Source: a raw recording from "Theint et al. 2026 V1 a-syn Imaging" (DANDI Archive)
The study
Lewy body dementias involve alpha-synuclein aggregates in cortical neurons and impaired visual perception. Thy1-jRGECO1a mice were injected in primary visual cortex (V1) with alpha-synuclein pre-formed fibrils, which seed aggregates, or a control solution, then imaged awake through a cranial window over the following months.

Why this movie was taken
It is one of many recordings made to measure spontaneous and visually evoked activity; it was not chosen for what it shows and may be uneventful. Awake head-fixed mouse, upper layers of V1, 6 months after injection; which injection is not stated. jRGECO1a (red calcium indicator, shown in grey) brightens in neurons and their processes when they fire; aggregates are not reported. Left: fluorescence, fixed contrast. Right: dF/F against each pixel's 30th percentile in this clip, smoothed, black 0% to white +60%; faint flickering grain is photon noise. By protocol, gratings in one of 8 directions were shown to the opposite eye for 1 s, with 3 s of gray between; onsets and directions are not in the file. Excerpt of 59.6 s, 150 frames, 0.4 s each (4 raw frames averaged). Rigidly aligned; motion in depth and bleaching uncorrected. Pixels 1.1 µm.

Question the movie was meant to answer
Do V1 neurons show calcium activity while the mouse views gratings, and where and when?

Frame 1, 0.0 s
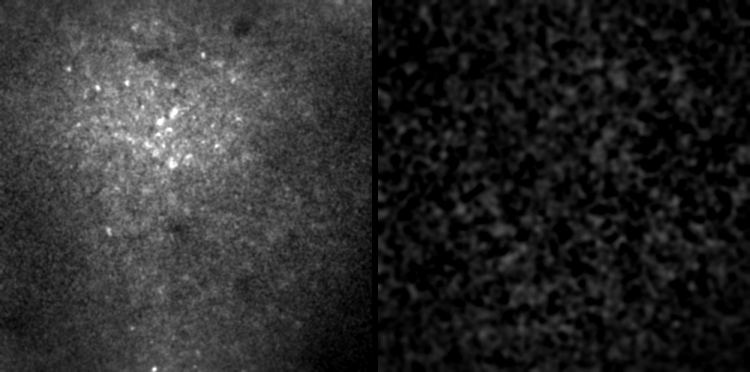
This is the upper cortex of V1 in an awake mouse, where excitatory, mainly pyramidal, neurons expressing jRGECO1a sit in a felt of dendrites and axons, the neuropil. Visual input reaches these cells from the thalamus through layer 4 and directly, and local recurrent and inhibitory circuits shape it. When a neuron fires, voltage-gated channels admit calcium, the indicator binds it and brightens within tens of milliseconds, then fades quickly as pumps clear the calcium: in V1 neurons of anaesthetised Thy1-jRGECO1a mice the signal halves in about 0.11 to 0.18 s (PMC6181368), so one brief burst should fill only one or two of these 0.4 s frames. In healthy mouse V1 many such cells prefer particular grating directions, so each stimulus should recruit a sparse, different subset, while arousal and locomotion can raise activity more broadly. Alpha-synuclein aggregates could disturb this balance, but neither the injection nor any aggregate can be read here.

At this moment the tissue is close to its resting level: dF/F shows only faint grain, with no cell body or process standing out. The baseline image is diffuse neuropil with few resolvable somata, as expected if resting calcium is low. The small steady puncta are probably dendrites or axons cut across, or indicator trapped in lysosomes, where jRGECO1a accumulates and no longer responds (PMC4846379); brightness alone does not make them active. The round dark gaps are probably vessels or unlabelled cells.

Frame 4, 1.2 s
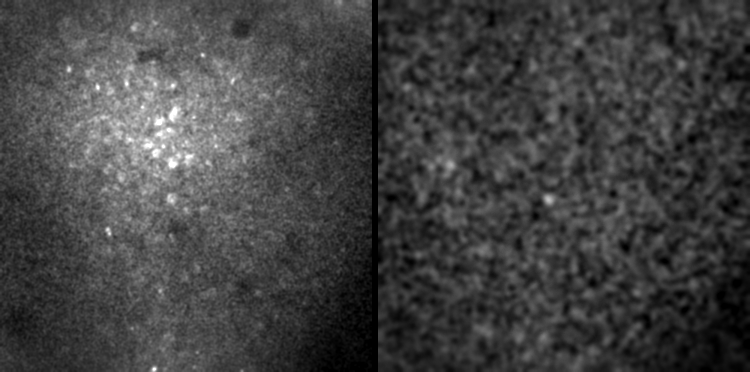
The cortex leaves its resting level: calcium rises weakly across much of the neuropil, and a cell becomes active on top of that. Mean dF/F is lowest at 0.4 s (about 2%), lifts at 0.8 s (7%) and reaches about 13% by 1.2 s. At 1.2 s a body about 10 µm across stands out just below the bright cluster, after a first hint at 0.8 s, and it also appears in the fluorescence image where little was visible before. Its size and its position on a faint ring fit a neuron that has just fired a short burst. A fainter spot to its left is less certain.

The diffuse rise probably sums many small signals in dendrites and axons, as shared input from a grating or an arousal change would produce; without onset times these cannot be told apart. Movement in depth explains it poorly, because the steady puncta and dark gaps keep their contrast within noise while the mesh between them brightens.

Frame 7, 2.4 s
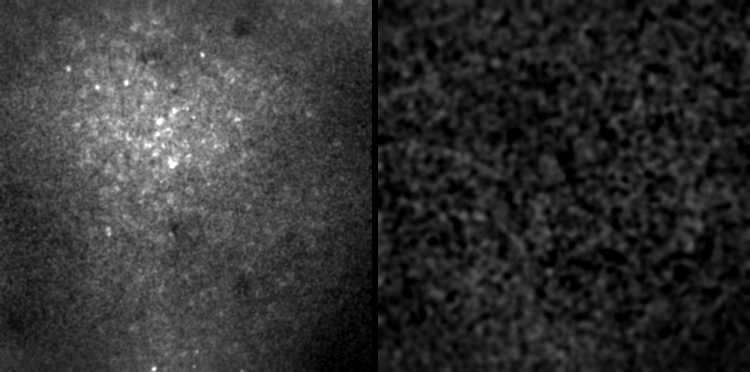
Neuropil calcium ebbs: the widespread rise falls over about 1.2 s, with a little under half of it still left at 2.4 s. This is slower than the indicator's own decay, so the shared input probably fades gradually rather than stopping at once. As it fades, a few compact sites become active at different moments. One near the lower edge is bright at 1.6 and 2.0 s, another in the upper right only at 2.0 s, and both are gone or nearly so by 2.4 s. These are probably neurons firing briefly, in keeping with sparse activity.

The body below the cluster drops to less than half of its 1.2 s strength by 1.6 s and is gone by 2.0 s, which is the speed expected of jRGECO1a in these mice after a short burst. The fainter spot to its left persists through 1.6 s, so it too is a fair candidate. Nothing ties this episode to a grating.

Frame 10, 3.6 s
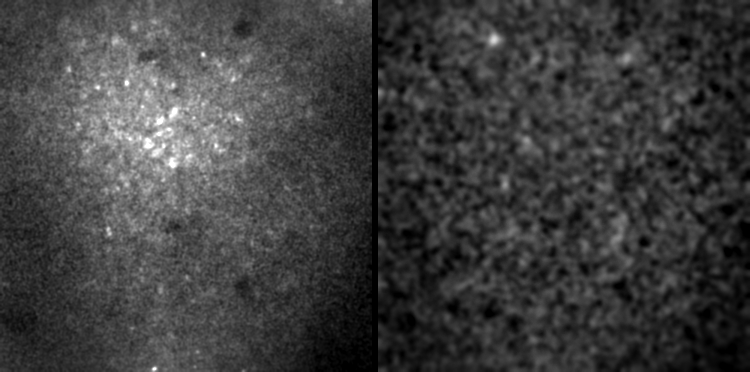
The neuropil stays modestly raised until 3.2 s, then brightens again across most of the field at 3.6 s. Before this, one roughly soma-sized site at the lower right stands out in both dF/F and fluorescence at 3.2 s and is mostly gone 0.4 s later. At 3.6 s a body near the top left brightens strongly in fluorescence and dF/F, with a fainter site at the upper right. These are probably neurons firing briefly; fading within one frame is what the indicator's fast decay predicts.

The two widespread rises begin roughly 2.8 s apart, less than the 4 s between grating onsets, so both cannot be onset responses; an offset response, arousal or spontaneous shared input remain possible. The steady puncta keep their contrast within noise, so movement in depth is not needed to explain the rise.

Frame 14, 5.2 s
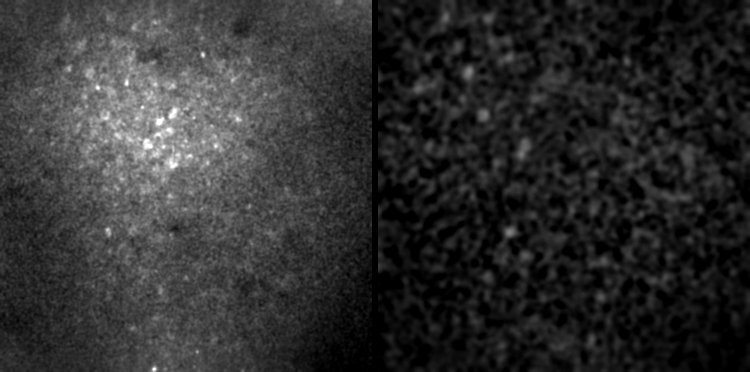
The neuropil reaches the peak of its second calcium rise at 4.0 s, then falls over about 1.2 s to a low level by 5.2 s. The fall is slower than the indicator's own decay, which fits shared input tapering off. It is slightly uneven: the lower part of the field remains a little brighter at 4.4 s than the rest.

Local activity is staggered across this episode. The body near the top left strengthens at 4.0 s and is nearly gone by 4.4 s, so it was active for two frames. A lower-right site is active at 4.4 and 4.8 s, and one below and left of the cluster appears at 4.8 s and weakens by 5.2 s. These fit brief firing in separate neurons, one after another.

Signals at the cluster and at a steady punctum to its right are less secure, because they sit on structures that are bright anyway. No site can be assigned to a grating.

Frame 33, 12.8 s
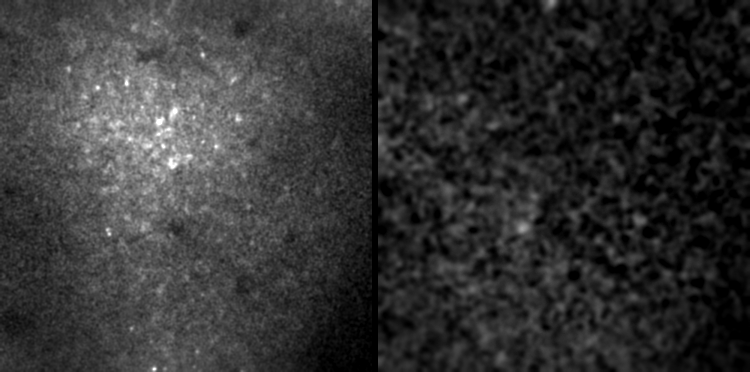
Several neurons now give clear, separate responses. The strongest are two at the upper left: one is bright from 5.6 to 6.4 s and its neighbour peaks at 6.0 s, each appearing in fluorescence as a body 10 to 11 µm across. A site inside the cluster follows at 6.8 and 7.2 s. In the upper right, one cell is active from 8.8 to 9.6 s, and another is faint at 8.8 s, strong at 10.4 s with a round body in fluorescence, and almost back at baseline by 10.8 s. A body at the left edge of the cluster then fires at 10.8 and 11.2 s. Rising and fading one after another, these cells do not fire in lockstep.

The neuropil is raised at 6.4 s, falls to very low levels at 7.6 s, is raised from 8.8 to 10.8 s and falls again at 11.6 s. The two lows are 4 s apart, like the gratings, but earlier rises came faster, so entrainment is unproven. Such uniform drops could reflect shared input or arousal ebbing. By 12.8 s calcium partly recovers, mostly on the left and below, with a compact site active below the cluster.

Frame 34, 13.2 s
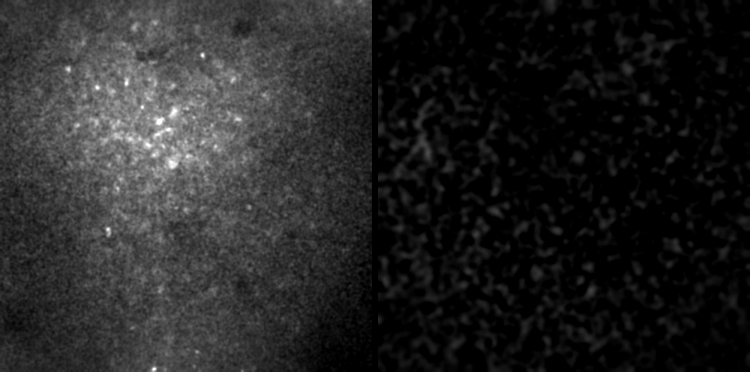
The neuropil drops back close to its resting level within a single 0.4 s step: the weak calcium signal present at 12.8 s, mostly on the left and below, is almost gone everywhere. The compact site below the cluster goes with it, leaving no dF/F signal above the grain and no cell body that can be called active.

Calcium clearance is fast enough to explain this. With a half-decay of about 0.11 to 0.18 s in V1 neurons of these mice (PMC6181368), less than a quarter of the signal should survive 0.4 s once firing stops. The step therefore suggests that the drive to many processes ended almost together, whereas in the two earlier falls, lasting about 1.2 s, it probably tapered. Two steady puncta look brighter and the gap below the cluster fainter here, hardly beyond noise, so a small depth shift may add to the drop but is not required.

This low follows the one at 11.6 s by only 1.6 s, so not every low fits the gratings' 4 s rhythm.

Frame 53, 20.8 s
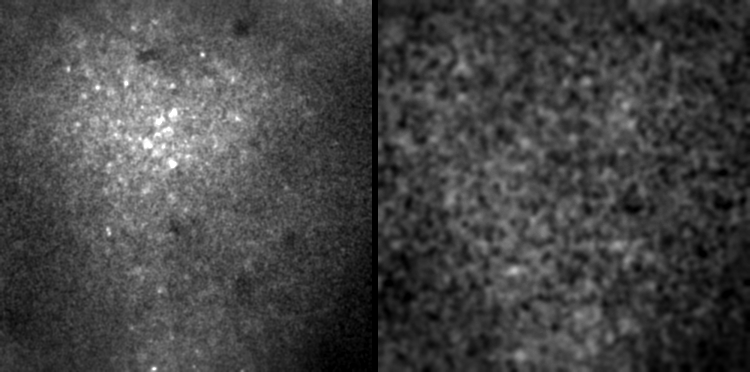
The neuropil fluctuates weakly around rest, then makes a stronger, field-wide rise. dF/F is slightly raised at 14.4 s, low from 15.6 to 16.4 s, modestly raised from 16.8 to 18.4 s, and nearly absent at 19.6 s. It then climbs through 20.4 s and by 20.8 s is higher almost everywhere, somewhat more in the centre and lower part of the field. Shared input or an arousal change recruiting many dendrites and axons at once could produce this; the steady puncta do not change with it, so refocusing is an unlikely cause.

The lows at 15.6 and 19.6 s continue the 4 s spacing of those at 7.6 and 11.6 s, as a grating-paced rhythm would. The extra low at 13.2 s still leaves it unproven.

A few neurons fire again. The lower-edge site of 1.6 to 2.0 s returns at 14.0 s, and the body at the left edge of the cluster returns at 18.8 s. At 20.8 s a lower-centre site and the upper-right cell of 8.8 s rise above the neuropil. Activity recurring at the same soma-sized places is what firing neurons would give.

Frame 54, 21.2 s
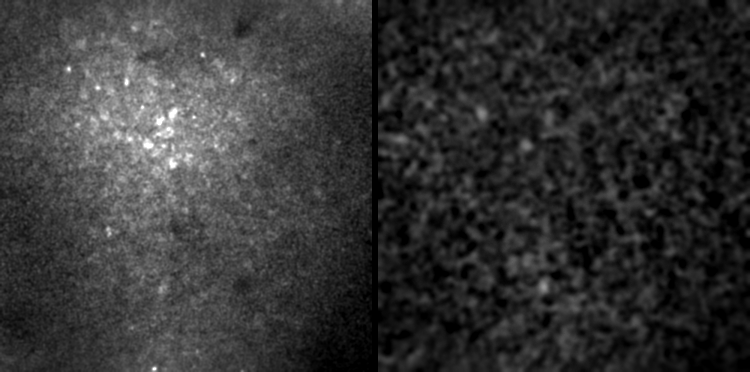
The neuropil loses about half of its field-wide rise within one 0.4 s step, leaving weaker dF/F over most of the field. This is no faster than jRGECO1a can follow: clearance alone could remove most of the signal in that time (PMC6181368), so input to the mesh is probably tapering rather than stopping at once. The steady puncta keep their average contrast through both the rise and this fall, so shared input or arousal remains a better explanation than a shift in depth.

One lower-centre site now stands out against the fall, where a soft, roughly soma-sized body appears in fluorescence. It is probably a neuron firing briefly, because its dF/F rises while the neuropil's falls, though a single frame cannot settle it. It lies apart from the lower-centre site of 20.8 s, which has faded. A remaining spot in the cluster coincides with a steady punctum, so it is poor evidence of firing.

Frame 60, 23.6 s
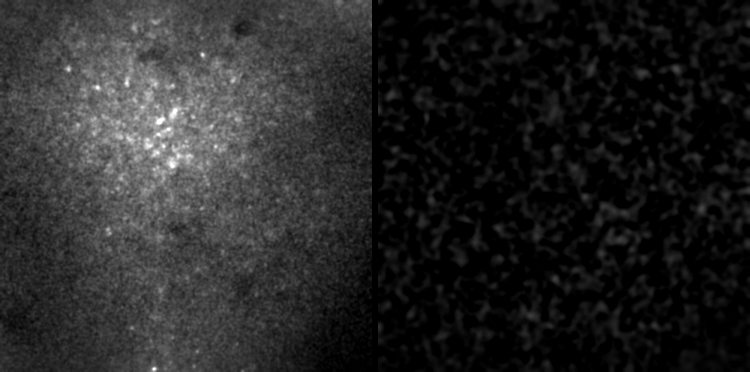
The neuropil settles to its lowest calcium of this stretch, interrupted by one weak field-wide rise. dF/F falls to about 3% by 22.0 s, lifts modestly at 22.8 s, then drops through 23.2 s to almost nothing at 23.6 s. The brief rise is probably shared input, and its collapse within 0.4 to 0.8 s is in keeping with the indicator's fast decay.

The best local candidate that recurs is an elongated site near a steady punctum at the lower left. It stands out at 22.8 s with a faint remnant at 23.2 s, and the same place was active at 4.8 s, so it is probably one neuron firing again. Another in the upper field at 21.6 s is stronger but lasts one frame, as does a weaker spot at the left. The lower-centre body of 21.2 s loses its dF/F by 21.6 s, which fits a short burst.

The low at 23.6 s extends the 4 s series, but another at 22.0 s keeps grating pacing unproven.

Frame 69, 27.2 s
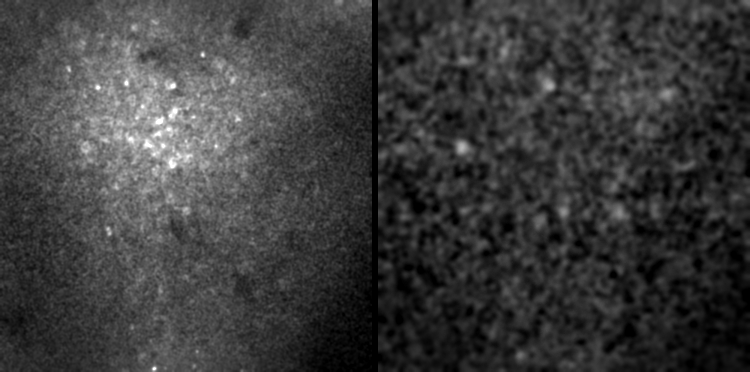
V1 moves from scattered local activity in quiet neuropil to a broad calcium rise. After a slight lift at 24.0 s, the neuropil is low again at 24.8 s, yet two compact sites in the upper field are active from 24.4 to 25.2 s, strongest at 24.8 s. The left one shows a soft body in fluorescence and is the same cell that fired at 3.6 and 4.0 s near the top left, which makes it a convincing neuron. Both are gone by 25.6 s; the right one reappears faintly at 26.0 s, perhaps a second, smaller burst.

After a weak lift at 26.0 s that holds, dF/F rises almost everywhere by 27.2 s, as shared input or arousal could cause. A site left of the cluster stands out with a round, soma-like body in fluorescence, so it is probably a neuron firing with the mesh; another is active just below the cluster. The active spot above the cluster is less secure, because it coincides with a steady punctum.

The quiet neuropil at 24.8 s breaks the run of raised levels at 8.8, 12.8, 16.8 and 20.8 s, weakening the case for grating pacing.

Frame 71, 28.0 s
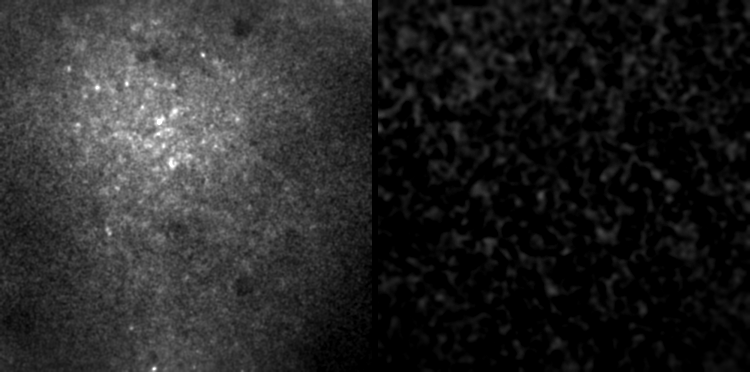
The neuropil loses its field-wide rise in two steps: dF/F eases slightly by 27.6 s, then collapses to near baseline everywhere by 28.0 s. A drop of this size within 0.4 s is what calcium clearance gives once firing stops in these mice, so shared input or arousal has probably ended abruptly. The steady puncta and dark gaps keep their contrast within noise, so a shift in depth is not needed.

The soma-like body left of the cluster has largely faded by 27.6 s, as expected after a single short burst. The site above the cluster also fades along with its punctum, so it remains uncertain. At 27.6 s, three compact sites stand out at the upper left. The uppermost has a soft body in fluorescence and is the strongest, probably a neuron firing briefly; the lowest sits on a small punctum. The right-hand upper-field cell of 24.8 s also flickers on again. None keeps a clear dF/F signal at 28.0 s, so each was active for about one frame.

This low comes 4.4 s after that at 23.6 s, close to the grating interval, but the intervening low at 24.8 s leaves pacing unproven.

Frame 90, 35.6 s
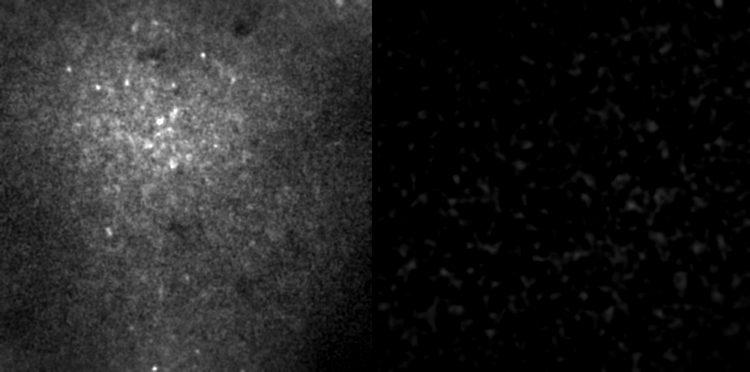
The cortex is quieter through this interval, but the neuropil makes two separate, short calcium rises. dF/F falls to almost nothing by 29.2 s, jumps across the whole field at 30.8 s to about 7%, is back near 2% by 31.6 s, lifts weakly again at 32.4 s, then ebbs to another low at 35.2 to 35.6 s. Shared input or arousal lasting under a second could produce each.

Four cells or processes are active in turn, all at places that fired before except one. The body at the left edge of the cluster brightens with the rise at 30.8 s. The body just below the cluster, first seen at 1.2 s, fires at 32.4 s and fades by 32.8 s. The upper-left cell of 6.0 s is weakly active at 33.2 s, and a site below and left of the cluster stays active from about 33.2 to 34.0 s, longer than a single burst would last.

The residual upper-left signal at 28.0 s is gone by 29.2 s. The 35.6 s low fits the 4 s series, but the 29.2 s low does not, leaving grating pacing unproven.

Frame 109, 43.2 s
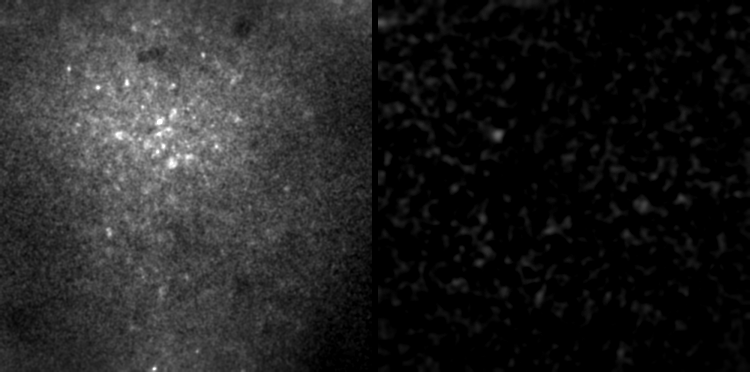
V1 neuropil makes repeated weak, field-wide calcium rises, while two separate cells left of the cluster fire at different times. dF/F is raised a little around 36.4 to 37.6 s, low at 38.0 s, highest briefly at 38.8 s, low again at 39.6 s, then on a plateau from 40.4 to 42.8 s before dropping near rest at 43.2 s. Shared input or arousal could drive this; the plateau needs input sustained for over 2 s, because the indicator fades much faster.

The outer site is active at 40.8 and 41.2 s, with a compact, nearly soma-sized spot in fluorescence, and had flickered at 27.6 s. The inner one, at the left edge of the cluster, is active at 42.8 s and still at 43.2 s, when the neuropil is quiet, so a field-wide change cannot explain it. It is the same body that fired at 11.2, 18.8 and 30.8 s, which makes it a convincing neuron. Several other sites brighten for one frame at 37.6 s.

The lows at 39.6 and 43.2 s fall near the 4 s series, but the low at 38.0 s does not, so grating pacing is still unproven.

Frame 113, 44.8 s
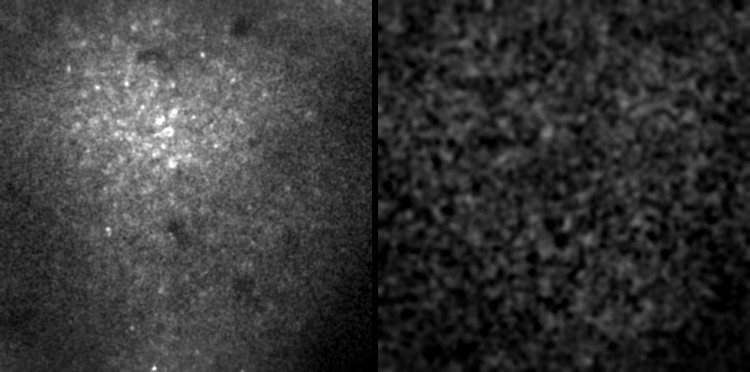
V1 neuropil passes through its quietest moment so far, then calcium rises across nearly the whole field. dF/F sinks from 43.2 s to almost nothing at 44.0 s, lifts faintly at 44.4 s and is clearly raised by 44.8 s. A grating or arousal could recruit many dendrites and axons this fast. The steady puncta do not sharpen or fade beyond noise, so movement in depth is a poor explanation.

One cell inside the cluster brightens at 44.4 s, ahead of most of the neuropil, and is still bright at 44.8 s. It looks like a ring about 10 µm across, which is how a cell body appears when the indicator fills the cytoplasm but not the nucleus. A faint ring was already there at rest, so it is probably a neuron that fires as the shared rise begins.

The inner body left of the cluster fades from 43.6 s, within two frames, as expected after a burst.

The raised levels at 36.8, 40.8 and 44.8 s are 4 s apart, compatible with grating pacing but unproven without onset times.

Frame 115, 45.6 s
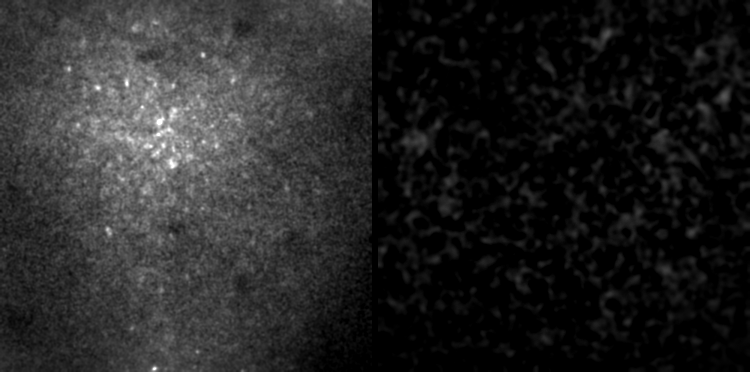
The neuropil gives up its field-wide calcium rise in two steps: dF/F is about halved by 45.2 s and near rest by 45.6 s. A fall over about 0.8 s fits shared input or arousal ebbing while pumps clear calcium. Weak patches survive toward both sides.

The ring-shaped cell in the cluster fades over the same 0.8 s, from its peak at 44.4 s to baseline by 45.6 s. A rise in one frame followed by this decay is the course of a jRGECO1a transient, and the steady puncta beside it hold their contrast, so firing is likelier than a structure passing through focus. A small site near the right edge of the upper field stands out at 45.2 s and stays faintly visible at 45.6 s; the same place was active at 8.8 s, so it is probably another neuron firing weakly. No other cell body stands clear of the grain.

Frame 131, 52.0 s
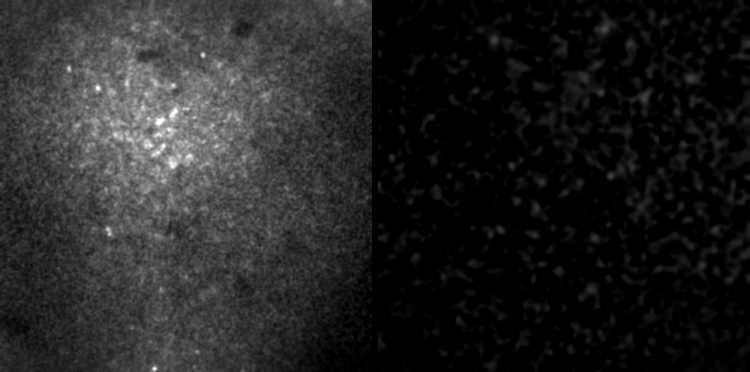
V1 neuropil goes through two more weak, field-wide calcium rises, and no neuron gives a strong response of its own. dF/F is raised almost everywhere at 46.8 and 47.2 s, lower and patchy at 47.6 s and nearly absent from 48.0 to 48.8 s. It is modestly raised again from 50.0 to 50.8 s, then near rest by 51.6 to 52.0 s, with weak remnants mainly toward the right. Shared input or arousal could recruit many processes this way.

The quietest moment, 48.8 s, falls where the raised levels at 36.8, 40.8 and 44.8 s predicted another rise, which weakens the case for strict grating pacing.

The right-edge site does not stand out again. A site inside the cluster that had fired at 6.8 to 7.2 s brightens for one frame at 51.2 s, a possible brief burst. At 52.0 s a faint lower-centre site coincides with a soft patch in fluorescence, too weak to call firing.

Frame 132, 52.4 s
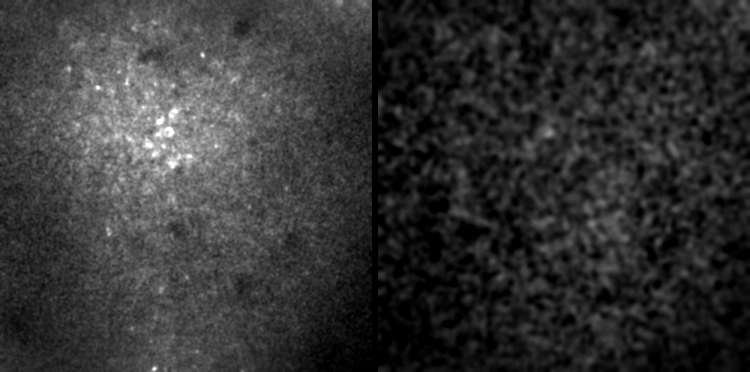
V1 neuropil makes another abrupt, field-wide rise: dF/F goes from near rest to raised almost everywhere within 0.4 s, most strongly in a broad patch right of and below the cluster. Shared input or arousal could recruit many dendrites and axons this quickly. A few steady puncta look weaker, at the edge of noise, so a small depth shift may add to it but would not by itself brighten the mesh everywhere.

The brightest site lies inside the cluster, where small spots give way to a compact ring. It is the same ring-shaped cell body that brightened at 44.4 and 44.8 s, also with a field-wide rise. Its return in the same place and shape suggests a neuron that fires when the shared input arrives.

The lower-centre site of 52.0 s is gone, along with its soft patch, so it gives no support for firing. This rise falls close to the earlier 4 s spacing, but the quiet moment at 48.8 s still leaves grating pacing unproven.

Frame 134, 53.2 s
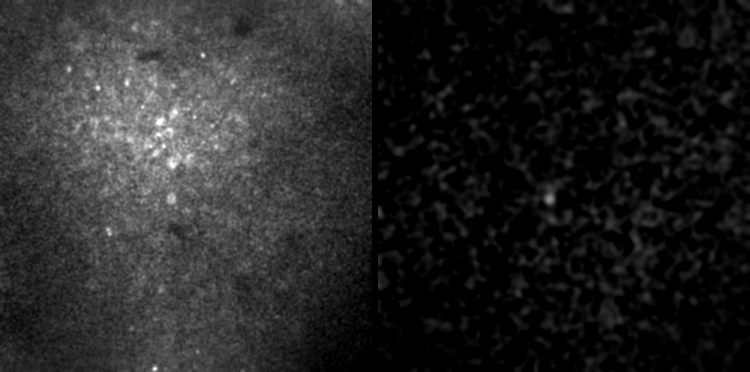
V1 neuropil gives up its field-wide calcium rise while one compact site just below the cluster becomes active. Most of the diffuse dF/F is gone by 52.8 s, with a further slight ebb to near rest at 53.2 s. Clearance in these mice is fast enough for this, so shared input or arousal has probably ended abruptly.

The new site is the only strong local signal. At 53.2 s a small, rounded body about 10 µm across brightens in fluorescence where there was only a faint ring, and its dF/F rises as the neuropil falls, so neuropil contamination cannot explain it. It lies exactly where a body brightened at 1.2 and 32.4 s, so it is very probably one neuron firing for the third time. The sites suspected nearby at 4.8 and 12.8 s are different places.

The cluster ring is still recognisable at 52.8 s and close to baseline by 53.2 s, a decay that fits a neuron clearing calcium.

